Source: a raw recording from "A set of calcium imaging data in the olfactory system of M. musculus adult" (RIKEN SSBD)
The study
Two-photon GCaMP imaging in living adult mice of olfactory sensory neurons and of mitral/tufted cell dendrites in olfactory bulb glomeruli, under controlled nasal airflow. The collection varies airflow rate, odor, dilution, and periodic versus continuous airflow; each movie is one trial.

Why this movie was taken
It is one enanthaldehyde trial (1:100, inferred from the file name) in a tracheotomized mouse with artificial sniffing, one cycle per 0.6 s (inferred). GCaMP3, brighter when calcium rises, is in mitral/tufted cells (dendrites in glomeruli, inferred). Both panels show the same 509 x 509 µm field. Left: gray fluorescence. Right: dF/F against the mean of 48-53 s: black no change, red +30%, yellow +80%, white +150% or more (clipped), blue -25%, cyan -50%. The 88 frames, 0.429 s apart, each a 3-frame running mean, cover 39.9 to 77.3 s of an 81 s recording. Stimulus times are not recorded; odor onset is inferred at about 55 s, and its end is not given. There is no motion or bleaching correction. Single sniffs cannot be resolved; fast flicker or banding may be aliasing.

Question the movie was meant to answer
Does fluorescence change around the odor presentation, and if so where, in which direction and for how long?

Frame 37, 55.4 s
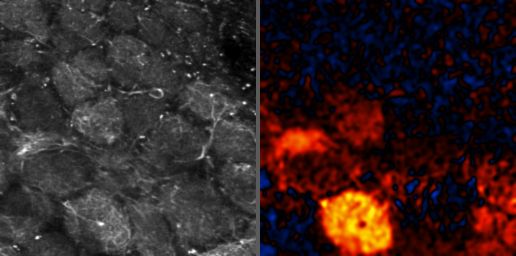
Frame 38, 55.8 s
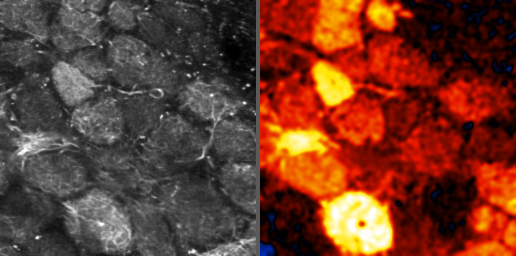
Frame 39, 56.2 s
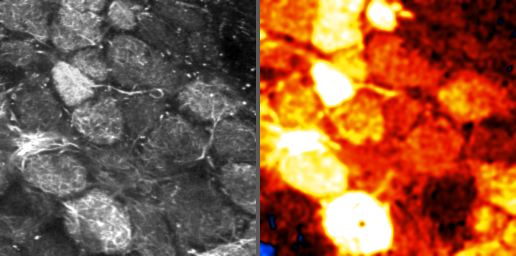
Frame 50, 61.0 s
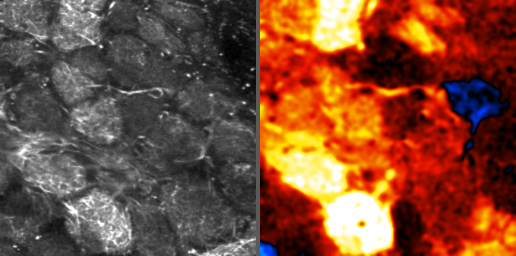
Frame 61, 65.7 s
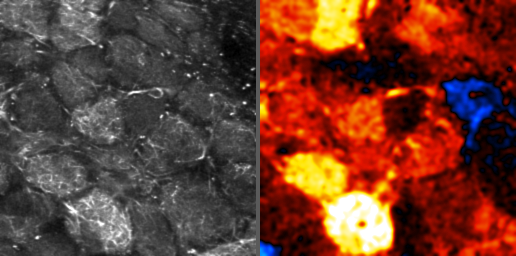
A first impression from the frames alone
One receptor channel reverses from excitation to suppression, and the suppression outlives the movie. Seen: the tuft rises with the odor response to roughly +80%, crosses baseline near 60 s, and stays near -20% until 77.3 s. The dip keeps the outline of the tuft plus the forked shaft, while the foot and a bright spot in the tuft keep their brightness. Known: glomerular output neurons can be excited or inhibited by odor. Inference: GABAergic interneurons, or loss of airflow-driven drive, hold dendritic calcium below its pre-odor level for over 15 s. An undershoot from calcium-activated potassium currents or calcium extrusion after strong activity is also possible. The dip starting in the shaft as well as the tuft suggests the whole dendrite is silenced, not only its synapses.

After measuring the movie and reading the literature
One odor channel dims and goes quiet
In one recording, 1 of 18 outlined glomeruli (odor-processing units) in a mouse's olfactory bulb first brightened with an odor, then fell about 20% below its starting level, lost most of its ongoing flicker, and stayed that way to the end of the clip, about 9-10 s past the apparent end of the odor.

One glomerulus of 18 outlined, in one trial, is excited by the odor and then falls below where it started. What could not be tested comes first: no repeat, air-only trial, sensory-axon signal or inert marker was available, so the cause stays open.

Seen: the tuft peaks at +101% at 56.7 s, crosses its pre-odor level near 60 s and stays at -20% to -24% to 77.3 s; the forked shaft falls by about a third. No other outlined glomerulus falls below -15%; one, at lower left, reaches -10.6% after the inferred odor end. The first reader's description holds, except that the peak is higher than +80% and the foot is too noisy to serve as a control.

The imaging is unlikely to have produced the dip. Lateral shift is under half a pixel in the frames checked, registration changes nothing, the surround keeps its fine structure, and a bright spot inside the tuft does not dim. The three-frame average smooths time but cannot create a 15 s plateau; the baseline window is not atypical, since the tuft stays above -7.5% before odor. The excerpt ends at 77.3 s, so recovery is unseen, and only 15 s of baseline is available.

The tuft also goes quiet. Its variation falls from 3.5% to 0.6%, a 16- to 34-fold fall in variance on non-overlapping frames. A component where a 0.6 s sniff would alias falls about 20-fold. I infer that ongoing activity, perhaps coupled to airflow, was turned down, and that the plateau is a quiet floor.

Several measurements go against a simple version. The lower-left glomerulus fluctuates as strongly beforehand, dips half as far and keeps fluctuating. Two regions lose fluctuation without dipping. Resting brightness predicts where the tuft dims better than the fluctuation map, whose controlled correlation (0.51) is just above its null (0.46).

When other glomeruli drop at 67-68 s, the inferred odor end, the tuft does not recover, so lateral inhibition from them alone fits poorly. Reduced excitatory drive is plausible (PMC8059884), but nerve block left bulb firing nearly unchanged (PMC3166066), and mitral cells have long silent periods, although odors seldom ended active ones (PMC4254087).

Suppression after excitation is known. What I did not find in print is loss of ongoing fluctuation lasting about 9-10 s past odor in one glomerulus; the source paper, unread, may plot it.

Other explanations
1. Z-shift or drift, 3%: no correction was applied, but surround and spots keep their structure and registration changes nothing. A z-shift confined to one outline is implausible.
2. Blood absorption or bleaching, 2%: the spot inside the tuft does not dim, and the strongest-responding glomeruli end above baseline (g215_97 +13.7%, top2 +11.8%).
3. Unusually high baseline ending by chance, 10%: only 15 s of baseline; mitral cells can fire in bursts of about 100 s (PMC4254087). Against: level before odor, and the fall continues directly from the odor response. A burst ended BY the odor belongs to the main reading.
4. Calcium-extrusion undershoot or after-hyperpolarization (inside the 35%): follows excitation, but no recovery in 15 s, and B130 with a larger, longer response (+147% peak) ends at only -4.3%.
5. Lateral inhibition (inside the 20%): other glomeruli are active from 60 to 67 s; but when they fall at 67-68 s the tuft does not recover.
6. Airflow changed, 5%: would affect many glomeruli; BL keeps its fluctuation. A uniquely airflow-sensitive glomerulus is not excluded.
7. Pre-odor fluctuation is motion or scan aliasing rather than activity, 12%: BL and one or two displaced masks fluctuate similarly. Against: registration leaves it unchanged (3.46 to 3.49%), tuft halves correlate at 0.92 while the right neighbor is at 0.02, and the same optics later give 0.63%.

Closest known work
Nearest opened: PMC8059884 (passages). Same: glomerular suppression during odor, with biphasic excitation-suppression in 3.5% of glomerulus-odor pairs of glutamate signal, and suppressed output calcium usually with reduced glutamate. Differs: mainly glutamate, 2-4 s odors, suppression scored to 0.5 s after odor. Left as new: the loss of ongoing fluctuation and its persistence about 9-10 s past the inferred odor end, in one glomerulus.
PMC4254087 (passages): active and silent states of mitral cells; odors seldom end bursts; mitral cells showed no excitation-then-inhibition sequence. Differs: single-unit spikes in rat.
PMC6597857 (passages): rare inhalation-linked suppression in GCaMP, depends on ongoing activity; single inhalations.
PMC8275716 (passages): calcium decreases to odor in awake mice by photometry; no spatial detail.
PMC3166066 (passages): nerve block left bulb firing largely unchanged.
PMC3610170 (passages): nothing matching in those passages. PMC4585128 (no match), PMC4219419 (nothing useful). PMC7378796: abstract only.

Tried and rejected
Foot as inert comparison: too noisy. Rule that noisy glomeruli undershoot: weak (Spearman -0.20, 115 discs that are not independent), contradicted by BL and gRb2. Single forked dendrite versus whole glomerulus: not resolvable. Fluctuation-loss map: reduced from r 0.73 to 0.51 by split frames and controls. Raw 30-fold variance ratio: replaced by 16-34-fold on non-overlapping frames. Displaced masks as a control for fluctuation: imperfect, since many still carry a fading odor response. Optical artefacts: see rivals.

